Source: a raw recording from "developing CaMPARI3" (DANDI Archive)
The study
CaMPARI is a fluorescent calcium sensor that violet light converts permanently from green to red while calcium is high. Its fluorescence also dims reversibly on binding calcium, opposite in sign to GCaMP. The authors expressed CaMPARI1 and candidate variants in mice with viral vectors and compared them by two-photon imaging of visual cortex.

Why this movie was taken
It is one of many recordings made to compare variants. Living mouse phpV10-7 (P60) expresses CaMPARI1 variant 10 after retro-orbital injection of a PHP.N-capsid virus. Imaging at 950 nm, 80 µm deep by the recording's name, during visual stimulation (type and timing not stored). Left: fluorescence; active neurons should darken. Right: same area, fall below each pixel's 85th percentile in this clip, in noise units (1 black, 14 white), so a calcium rise would light up. The clip runs 0 to 59.6 s, 150 frames 0.4 s apart, each averaging 12 raw frames (1168-2967 of 9640), smoothed in time and space; 172x172 px crop of a 512x512 field, enlarged 2-fold. Scale unknown. Crop and excerpt were chosen using the authors' traces, not at random. Motion and bleaching are uncorrected; noise gives flickering mottle, and movement, bleaching, stray light or vessel shadows can also show. No structures are labelled.

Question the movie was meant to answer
Does the sensor's fluorescence change over time during visual stimulation, and if so where, when and in which direction?

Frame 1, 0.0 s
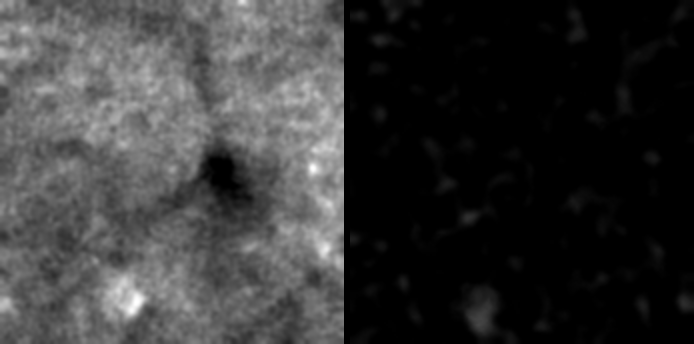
This is the upper cortex of a living mouse, where a CaMPARI1 variant reports calcium in cells reached by the virus. At about 80 µm, probably layer 1 or its border with layer 2, tissue is mostly neuropil, the felt of dendrites and axons, with few cell bodies. When a neuron fires, voltage-gated channels admit calcium; the sensor binds it and dims, then recovers as pumps and exchangers clear the calcium. Violet light would make a permanent green-to-red record, but the question here is whether the reversible dimming follows activity during visual stimulation.

At the start, sensor fluorescence is diffuse through the neuropil, and one compact bright body, probably a neuronal soma, stands out near the lower edge. An almost sensor-free gap with thin dark branches is probably a blood vessel, since plasma and blood cells carry no sensor, or its shadow. The fall map is nearly silent except for a weak patch over that bright soma, so its fluorescence already sits somewhat below its own upper level. That could be modest calcium elevation or the tail of an earlier response, but slight movement of a bright cell could do the same. The scattered faint specks are at noise level, so the surrounding neuropil shows no coordinated calcium rise.

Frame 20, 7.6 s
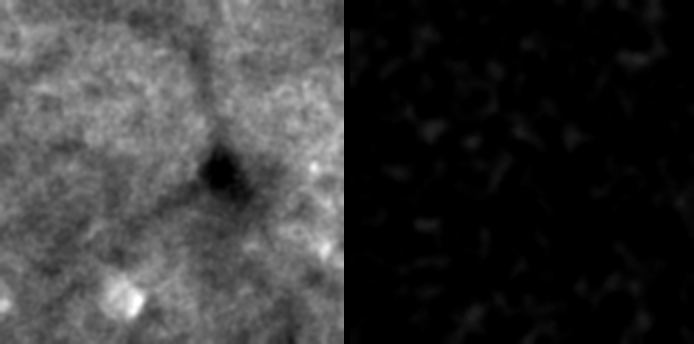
The bright soma recovers from its early dimming within about three seconds. It sits about 5% below its upper level at 0.8 s, still about 2% below at 2.4 s, at that level by 3.2 s, and slightly above it around 6 s. Its weak patch in the fall map fades over the same seconds and has not returned by 7.6 s. If the early dimming was calcium, this is recovery: pumps and exchangers lower cytosolic calcium and the sensor regains its fluorescence. A small change of imaging plane could also contribute, because the vessel branches and the thin process beside them are a little clearer around 2 to 3 s. The tissue does not slide sideways, so lateral shift is not the cause.

The neuropil brightens by about 1% with the soma's recovery, then falls back by nearly 2% between 6.0 and 7.6 s, too little to call a widespread calcium rise. One tiny weak spot near the upper right recurs from 2.4 s onward, too faint to assign to a dendrite or axon. The slightly denser mottle at 7.6 s is scattered and remains at noise level, so it is not yet a response.

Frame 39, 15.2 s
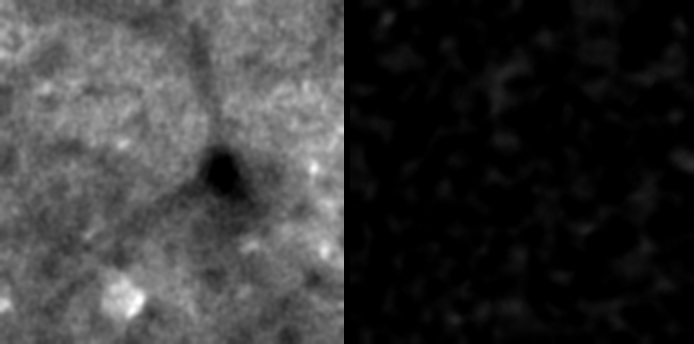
The bright soma dims slightly for about five seconds, by 3 to 4% from 8.0 to 13 s, then recovers to its upper level by 14.4 s. The fall map shows a weak patch over its lower part, clearest at 8.8 to 9.6 s and thinner after 10 s. A small, sustained calcium rise would look like this, but the change is barely above the cell's own slow drift, and at first it favours the lower side of the cell. The tissue does not move measurably sideways; a slight change of plane remains possible.

The tiny spot near the upper right recurs at 8.8, 10.0 and 11.2 s and, slightly displaced, at 14.0 s. Its persistence makes pure noise less likely, but neuropil activity and movement there cannot be separated.

Elsewhere, the neuropil shows no sustained response. It dims by about 1 to 2% across the whole field around 11 to 13 s and again by 15.2 s, and is back at its upper level at 10.0 and 14.0 s. Such a uniform, small fluctuation could be weak shared synaptic input or a brightness change. The presumed vessel does not steadily widen or narrow, so no dilation is evident.

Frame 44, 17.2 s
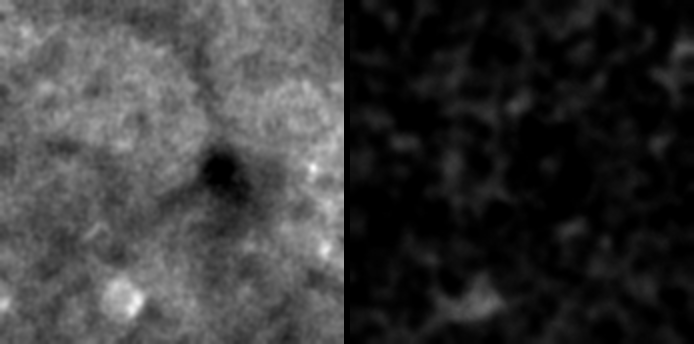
The bright soma starts to dim, as expected if calcium is entering it. It falls from about 2.5% below its upper level at 16.0 s to 7% below at 17.2 s, and its patch in the fall map grows steadily through 16.4 and 16.8 s to stand well above the mottle. Spikes opening voltage-gated channels could produce this by loading the sensor with calcium faster than pumps remove it. The smoothing in time blurs the true onset.

The neuropil dims at the same time, from about 1% to nearly 3% below its level across the whole field, which the fall map shows as thickening mottle. Calcium rising in dendrites and axons with the soma would do this, but so would a drop in overall brightness, which could explain up to about 3% of the soma's fall. The rest, about 4%, belongs to the cell alone.

Movement gets little support: the tissue does not shift sideways and the vessel branches keep nearly the same contrast. The patch is strongest over the lower part of the soma, though, so a slight change of plane through this brightest part of the cell is not excluded.

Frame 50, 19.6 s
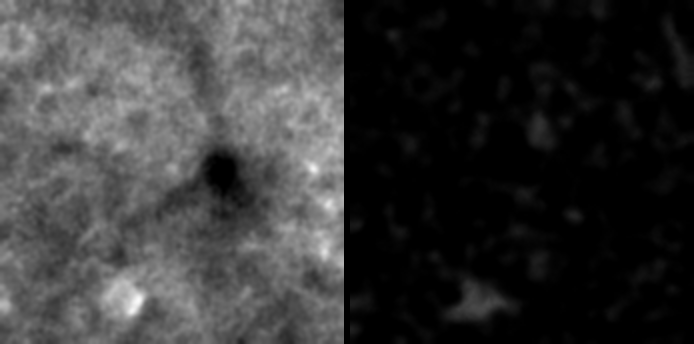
The bright soma stays dimmed on a plateau while the surrounding tissue partly recovers, which makes a calcium rise in this one cell more plausible. It holds about 8% below its upper level from 17.6 to 19.2 s and eases to about 6.5% by 19.6 s, while the neuropil climbs from nearly 3% to about 1% below its own level. The cell's dimming beyond the tissue around it is therefore greatest at about 19.2 s, near 6.5%. Continued calcium entry, or slow clearance and release from the sensor, could hold the cell dim for these seconds.

Movement cannot be excluded but is not evident: the vessel branches keep nearly constant contrast and the tissue does not shift sideways. From 18.8 s the patch in the fall map becomes ragged and reaches beyond the cell on one side. That extension could be a dendrite, but it is no stronger than a slight change of plane would make it. A weak new spot from 18.8 s lies beside the upper vessel branch, where displacement of the vessel or its shadow is likelier than neuronal activity.

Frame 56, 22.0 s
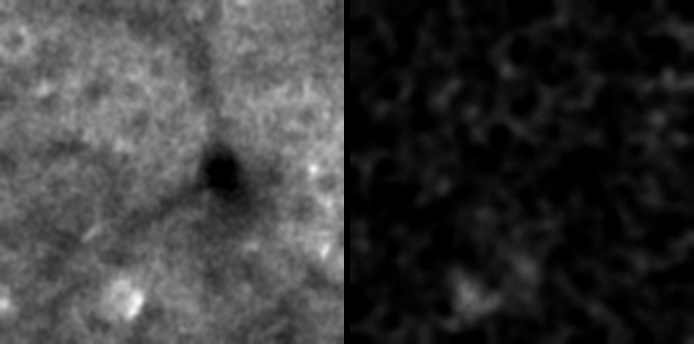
The bright soma regains most of its fluorescence, then starts to dim again, this time together with the neuropil. It climbs from about 6.5% below its upper level at 19.6 s to about 2.5% below at 20.8 s, when the whole fall map is nearly silent. That ends an episode of about four seconds, as expected if pumps and exchangers clear calcium and the sensor releases it. The neuropil returns to its level in the same second, so part of the recovery is shared.

The second dimming builds from about 21.2 s. By 22.0 s the soma is about 8% down and the neuropil about 3% down in every part of the field; a weaker patch lies in the tissue toward the vessel. Stimulus-driven or arousal-related input could raise calcium in dendrites, axons and soma together. A drop in overall brightness could explain the shared 3%, but not the extra 5% in the soma. The thin process near the lower vessel branch becomes slightly clearer, barely beyond noise, and the tissue does not slide sideways, so movement has little direct support here.

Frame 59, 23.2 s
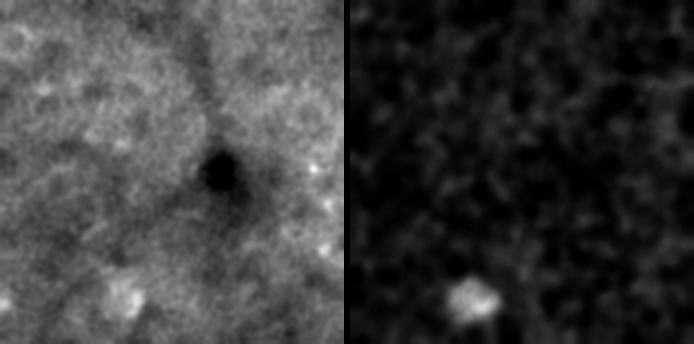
The bright soma dims further and increasingly beyond its surroundings, the best evidence so far for calcium rising inside one cell. It falls from about 8% to 13% below its upper level between 22.0 and 23.2 s, and its patch in the fall map fills in to a compact shape matching the cell body, the strongest yet. Repeated spiking could do this by opening voltage-gated channels faster than pumps clear the calcium, with the sensor's own binding adding to the slow rise.

The shared dimming also deepens: the neuropil drops from nearly 3% to nearly 4% below its level, evenly across the field, although the weaker patch toward the vessel fades into it. Diffuse calcium in dendrites and axons could do this, as could a fall in overall brightness; either way it accounts for less than a third of the soma's change.

The lower vessel branch loses a little definition by 23.2 s, so a slight change of plane may contribute, but there is no sideways shift. The dimming is somewhat greater along the soma's bright lower edge yet clear in its upper part too. A real response is therefore probable.

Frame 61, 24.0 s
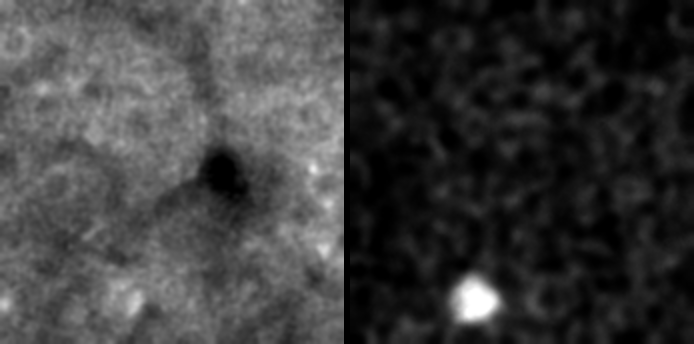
The bright soma dims steeply to about 17% below its upper level at 24.0 s, making a calcium rise inside this cell the likeliest explanation. Its patch in the fall map strengthens at 23.6 s and by 24.0 s is white over much of the cell body, at the top of its scale, but the fluorescence itself still reads the depth of the fall. A burst or sustained train of spikes would do this, with calcium entering through voltage-gated channels faster than pumps remove it and binding more of the sensor. The size is plausible: CaMPARI1 neurons in mouse visual cortex typically dim by about 10% to a visual stimulus (PMC9871923).

The neuropil reaches about 4% below its level at the same moment, evenly across the field. Whether that is widespread dendritic and axonal calcium or a brightness drop, more than 13% of the soma's fall remains its own. Movement explains little: the tissue does not slide sideways, the vessel contrast is only slightly low, and the whole cell body dims, most along its bright lower edge. No dendrite can be traced from the soma. With stimulus timing unknown, a visual response cannot be told from spontaneous firing.

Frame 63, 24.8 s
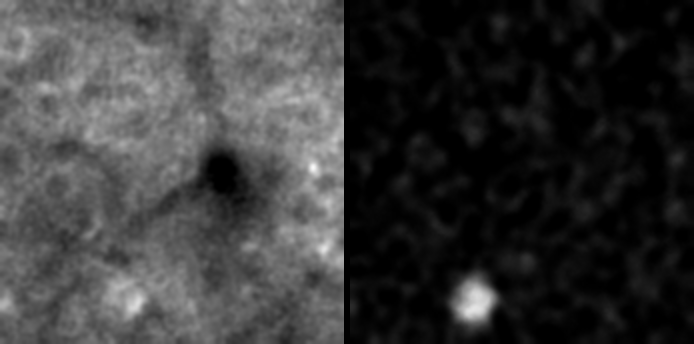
The bright soma has passed its peak and starts to regain fluorescence, as expected once calcium removal outpaces entry. It climbs from 17% below its upper level at 24.0 s to 16% at 24.4 s and 14% at 24.8 s, and its patch in the fall map goes from white over most of the cell to pale grey. Firing has probably slowed or stopped, letting pumps and exchangers lower calcium and the sensor release it. The cell is still far below its upper level, so calcium probably remains raised.

The patch shrinks little and keeps the shape of the cell body as it weakens, which suits a change inside the cell better than a sideways shift. The neuropil recovers in step, from about 4% to 2% below its level across the field. That shared part, whether calcium clearing from dendrites and axons or returning brightness, may account for over half of this first small brightening of the soma but not for the large dimming that remains. No dendrite or neighbouring cell body shows a matching response of its own.

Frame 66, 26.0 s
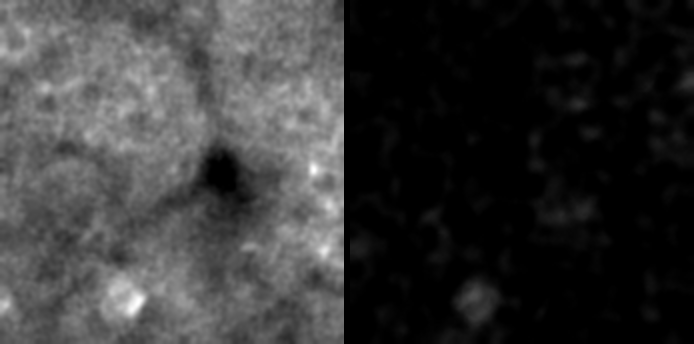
The bright soma regains most of its lost fluorescence, as expected if calcium removal now outpaces entry. It climbs from 14% below its upper level at 24.8 s to about 6% at 26.0 s, and half of the peak dimming is gone about 1.6 s after 24.0 s. Firing has probably stopped or nearly so: pumps and exchangers clear calcium and the sensor releases it. Purified CaMPARI1 releases calcium at about 0.29 per second (PMC6202339), a half-time near 2.4 s, so this variant may release faster, though smoothing and shared brightness changes blur the rate. A weak remainder may be residual calcium.

The patch in the fall map fades in place over the whole cell body, which favours a change inside the cell. The lower vessel branch stays slightly less distinct by 25.6 to 26.0 s while the soma keeps recovering, so a return of focus is unlikely to explain it. Weak spots beside the vessel from 25.2 s probably reflect small displacement there. The neuropil also brightens, from about 2% to 1% below its level, but this is small beside the soma's change.

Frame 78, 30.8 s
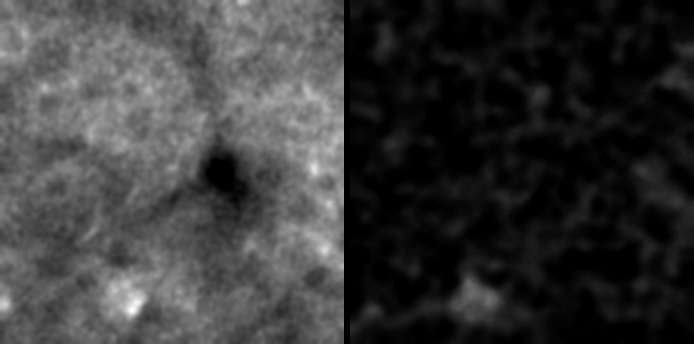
The bright soma recovers to within about 4% of its upper level, then dims again more slowly. Its patch in the fall map breaks into faint remnants by 26.8 to 27.2 s, about three seconds after the 24.0 s peak, so calcium has probably fallen close to its earlier level. The cell again shows a bright rim around a duller centre, probably cytoplasm around a nucleus with less sensor.

The soma then slides from about 5% below at 28.4 s to about 9% below at 30.8 s, and a small spot over it grows into a moderate patch, still far below the peak. Renewed low-rate firing could do this. The neuropil dims with it, from about 1% to nearly 3% below its level across the field, so part of the fall is shared, as calcium in dendrites and axons or a brightness drop would make it. About 6% remains the soma's own.

The patch is irregular and spills past the cell along the lower edge, and the thin process near the lower vessel branch becomes clearer, so a slight change of plane may contribute. With no sideways shift, calcium and a plane change cannot yet be ranked.

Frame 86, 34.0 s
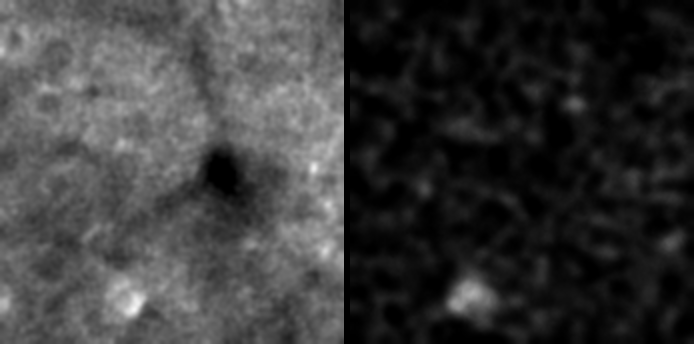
The bright soma's renewed dimming deepens into a sustained episode, so calcium becomes the likelier explanation. It reaches about 11% below its upper level at 32.0 s, eases to about 9.5% at 33.2 s and returns to 11% at 34.0 s, still shallower than at 24.0 s. Its patch in the fall map rounds up to match the cell body by 32.0 to 32.4 s. Renewed moderate firing, with calcium entry roughly balanced by clearance, could hold the sensor partly bound like this.

The neuropil stays about 2.5 to 3% below its level across the field and wavers with the soma, so some of the dimming is shared, through diffuse calcium or brightness. About 7 to 8% belongs to the soma. Weak spots between soma and vessel around 32.0 to 32.8 s fade by 33.6 s while the soma stays dim. The vessel branches and thin process keep nearly normal contrast and the tissue does not slide sideways, which argues against a sustained plane change.

Several faint rings are visible in the tissue, probably somata with sensor-poor nuclei, so this plane holds more cell bodies than I first suggested. None shows a matching response.

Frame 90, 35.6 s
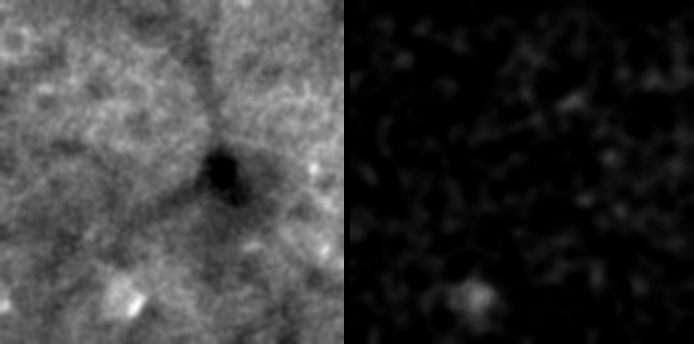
The bright soma reaches the deepest point of this sustained dimming, then starts to recover, as expected if firing eases and calcium removal overtakes entry. It is about 12% below its upper level at 34.4 to 34.8 s, 9% of that beyond the neuropil, slightly deeper than at 32.0 s, and back to about 9% below by 35.6 s. Its patch in the fall map rounds out to fill the cell body by 34.8 to 35.2 s, which favours calcium held raised throughout the cell by moderate firing.

The neuropil starts to brighten slightly earlier, from about 3% to 2% below its level between 34.0 and 35.6 s, so a small part of the soma's recovery is shared with the whole field. By 35.6 s the patch is ragged and stronger on one side, and the thin process near the lower vessel branch has faded a little, but the vessel branches keep their contrast, so there is no clear plane shift. The weak spot beside the upper vessel branch persists and elongates, probably reflecting displacement there. No other soma responds.

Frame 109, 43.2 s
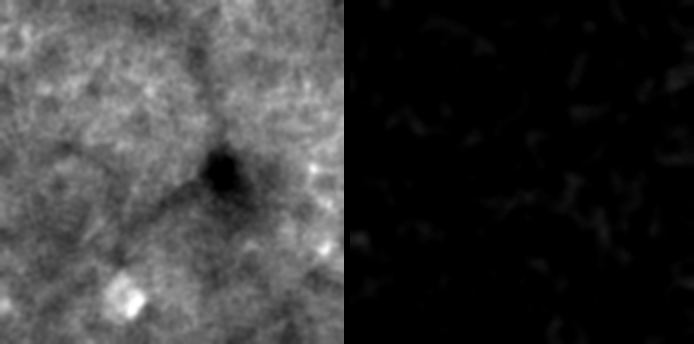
The bright soma completes its recovery, wavers twice, then returns to its upper fluorescence level, so its calcium has probably returned to rest. It is about 2% below that level at 36.8 s, two seconds after it was nearly 12% below, as expected once firing stops and pumps and exchangers clear the remaining calcium.

It then dips to about 5% below at 38.0 s and 7% below at 40.8 s, and recovers by 43.2 s. The fall map shows only a faint patch at 40.8 s. The neuropil is about 2% down over the same seconds, leaving roughly 3 to 5% in the soma. A few spikes could do this, but around 40 s the upper-left ring and the lower vessel branch also lose contrast, the clearest sign of a plane change so far. Movement is therefore at least as likely for the 40.8 s dip; the larger dimming at 32 to 35 s had no such loss of contrast.

By 43.2 s the soma and neuropil are both at their upper levels and the whole map is almost silent, so bleaching has cost little fluorescence and the field-wide dimming is reversible.

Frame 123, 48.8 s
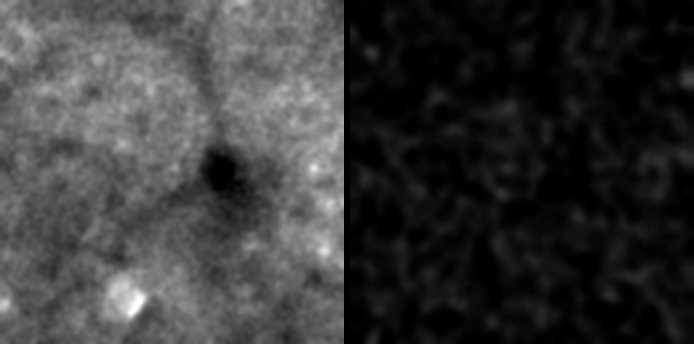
The bright soma first brightens to the highest level seen so far, about 4% above its usual upper level at 46.4 s, then falls back, ending about 3% below that level at 48.8 s. Calcium below its usual resting level, or a slightly better plane through the cell, could explain the brightening. The fall map hides most of the drop because it shows only fluorescence below that upper level, so no clear patch forms over the soma. Its return to and above this level supports the view that its earlier dimmings were separate episodes, not steady bleaching.

The neuropil is at its upper level until 46.0 s, then dims by about 2 to 2.5% across the whole field by 48.0 to 48.8 s, with mottle covering most of the map. Weak, shared synaptic input could raise calcium in many dendrites and axons. However, the thin process near the lower vessel branch and that branch itself are less distinct around 48 s, so a small plane change is also possible. A brightness drop could cover the neuropil's fall and about a third of the soma's 7% fall; the rest could be modest calcium or focus.

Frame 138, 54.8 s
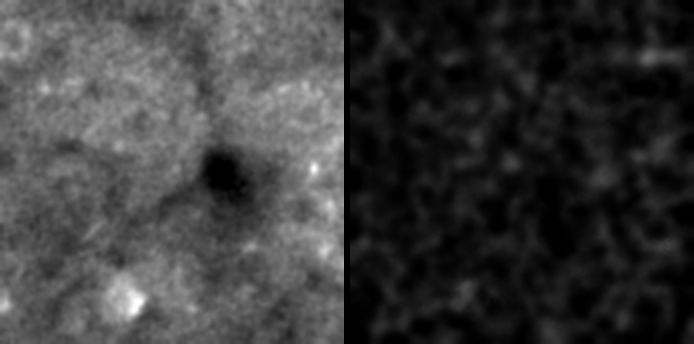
The bright soma shows no clear calcium response. It wavers 1 to 4% below its upper level until about 54 s and reaches nearly 6% below by 54.8 s, but most of that is shared with the tissue around it, leaving only about 2%. Only a weak spot lies over one side of it, no stronger than spots elsewhere, so firing need not have resumed.

The neuropil changes more clearly: it stays about 2 to 3% below its upper level, recovers slightly by 53.6 s, then drops to nearly 4% below by 54.8 s across the whole field, as deep as at 24.0 s. Synchronous input could raise calcium in many dendrites and axons without making this soma fire, but a brightness drop would look the same.

A short streak near the upper right strengthens from 52.8 to 54.8 s, close to where a weak spot recurred early in the clip, and a patch beside the vessel stands out at 53.6 s and is broader at 54.8 s. Synaptic input or firing could raise calcium locally in dendrites or axons like this. Displacement is likelier, especially beside the vessel's dark shadow; the tissue next to the streak brightens as the streak dims.

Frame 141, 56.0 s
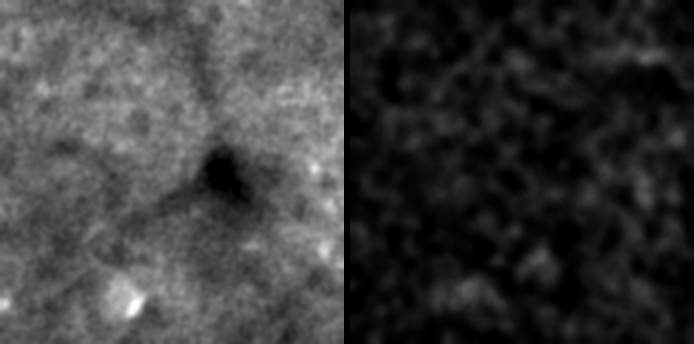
The bright soma may be starting a weak new dimming. It falls to about 7% below its upper level by 56.0 s, but the neuropil is itself about 4% down across the whole field, so only about 3% belongs to the cell. The spot over one side of it at 54.8 s grows by 55.6 to 56.0 s into a faint arched patch across its upper part, which spills past the cell on both sides while the lower edge stays bright. In the 24.0 s episode the whole cell body dimmed, most of all that lower edge. A few spikes could still raise calcium slightly, but a small change of plane through the cell would suit this uneven pattern better.

A second faint patch appears at 55.6 s in the neuropil between soma and vessel and strengthens by 56.0 s. Local dendritic or axonal calcium is possible, as is displacement of the nearby vessel shadow. The vessel branches and thin process change too little over this second to decide.

The streak near the upper right persists, slightly longer and less compact, with no clear rise and fall; slow displacement therefore fits it at least as well as activity.

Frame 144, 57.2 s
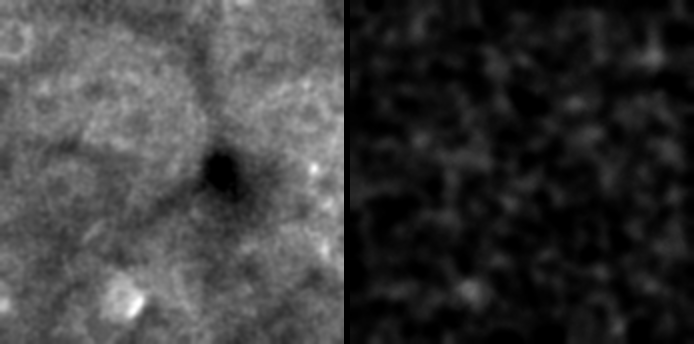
The bright soma keeps a weak dimming that is now confined within the cell, so a small calcium rise is a little more plausible than at 56.0 s, though still unproven. The soma is about 8% below its upper level at 56.8 s and 7.5% at 57.2 s, but the neuropil is about 4% down everywhere, leaving about 4% in the cell. Its faint arched patch in the fall map loses its spill past the cell between 56.4 and 56.8 s and becomes a compact spot over the centre and upper part. A few spikes could hold calcium slightly raised like this.

The lower edge stays near its upper level relative to the tissue, however, whereas it dimmed most at 24.0 s. A section passing closer to the soma's probably sensor-poor nucleus would dim its centre in this way, although the upper-left ring and vessel branches give no clear sign of a plane shift.

The patch between soma and vessel fades into the mottle by 56.8 s, so it gives no evidence of sustained dendritic or axonal calcium. The upper-right streak persists but shortens and changes shape, which still fits displacement.

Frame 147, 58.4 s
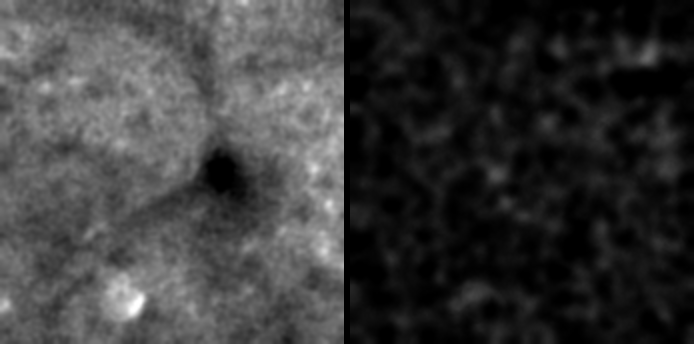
The bright soma gives no sign of a growing calcium response: its weak dimming eases. It rises from 7.5% to about 6% below its upper level between 57.2 and 58.4 s, with the neuropil still about 3.5% down, so only about 3% is the cell's own. Its compact spot in the fall map fades by 57.6 s, then spreads by 58.0 to 58.4 s into a fainter arch that again spills past one side, while the lower edge stays bright. The changing shape weakens the slight preference for calcium I gave at 57.2 s, although clearance after a few spikes cannot be excluded.

The upper-left ring and vessel branches keep nearly the same contrast over this second, so a plane shift is possible but not evident. A few faint spots emerge along and just beside the lower branch by 58.4 s, where its displaced shadow is likelier than dendritic or axonal calcium.

The upper-right streak persists beside a band of tissue at its upper level, and this pairing also favours displacement. The rest of the neuropil recovers slightly and evenly, with only faint mottle.

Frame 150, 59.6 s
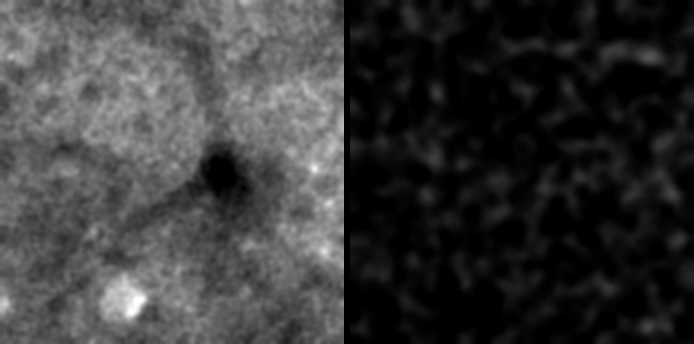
The bright soma ends the clip about 2% below its upper fluorescence level, no lower than the tissue around it, so its calcium is probably at rest. The faint arch over it in the fall map shrinks to a trace by 58.8 s and is gone by 59.2 s. Clearance after a few spikes could do this, but the arch's changing shape still favours movement.

The upper-right streak lengthens into a thin, broken line by 59.2 to 59.6 s. An active axon or dendrite could look like this, but no matching process is visible, and the line borders tissue at its upper level, so displacement remains likelier. The spots along the lower vessel branch break up into shifting mottle.

Across the clip, then, this soma dims reversibly, most convincingly around 24.0 s, by about 17%, and less deeply around 31 to 36 s, by up to 12%, as expected for calcium rises. The neuropil dims by up to 4% at 24.0 s and about 3% at 31 to 35 s, evenly across the field; that could be diffuse calcium or brightness. No other soma responds, and without stimulus timing neither episode can be called visual.

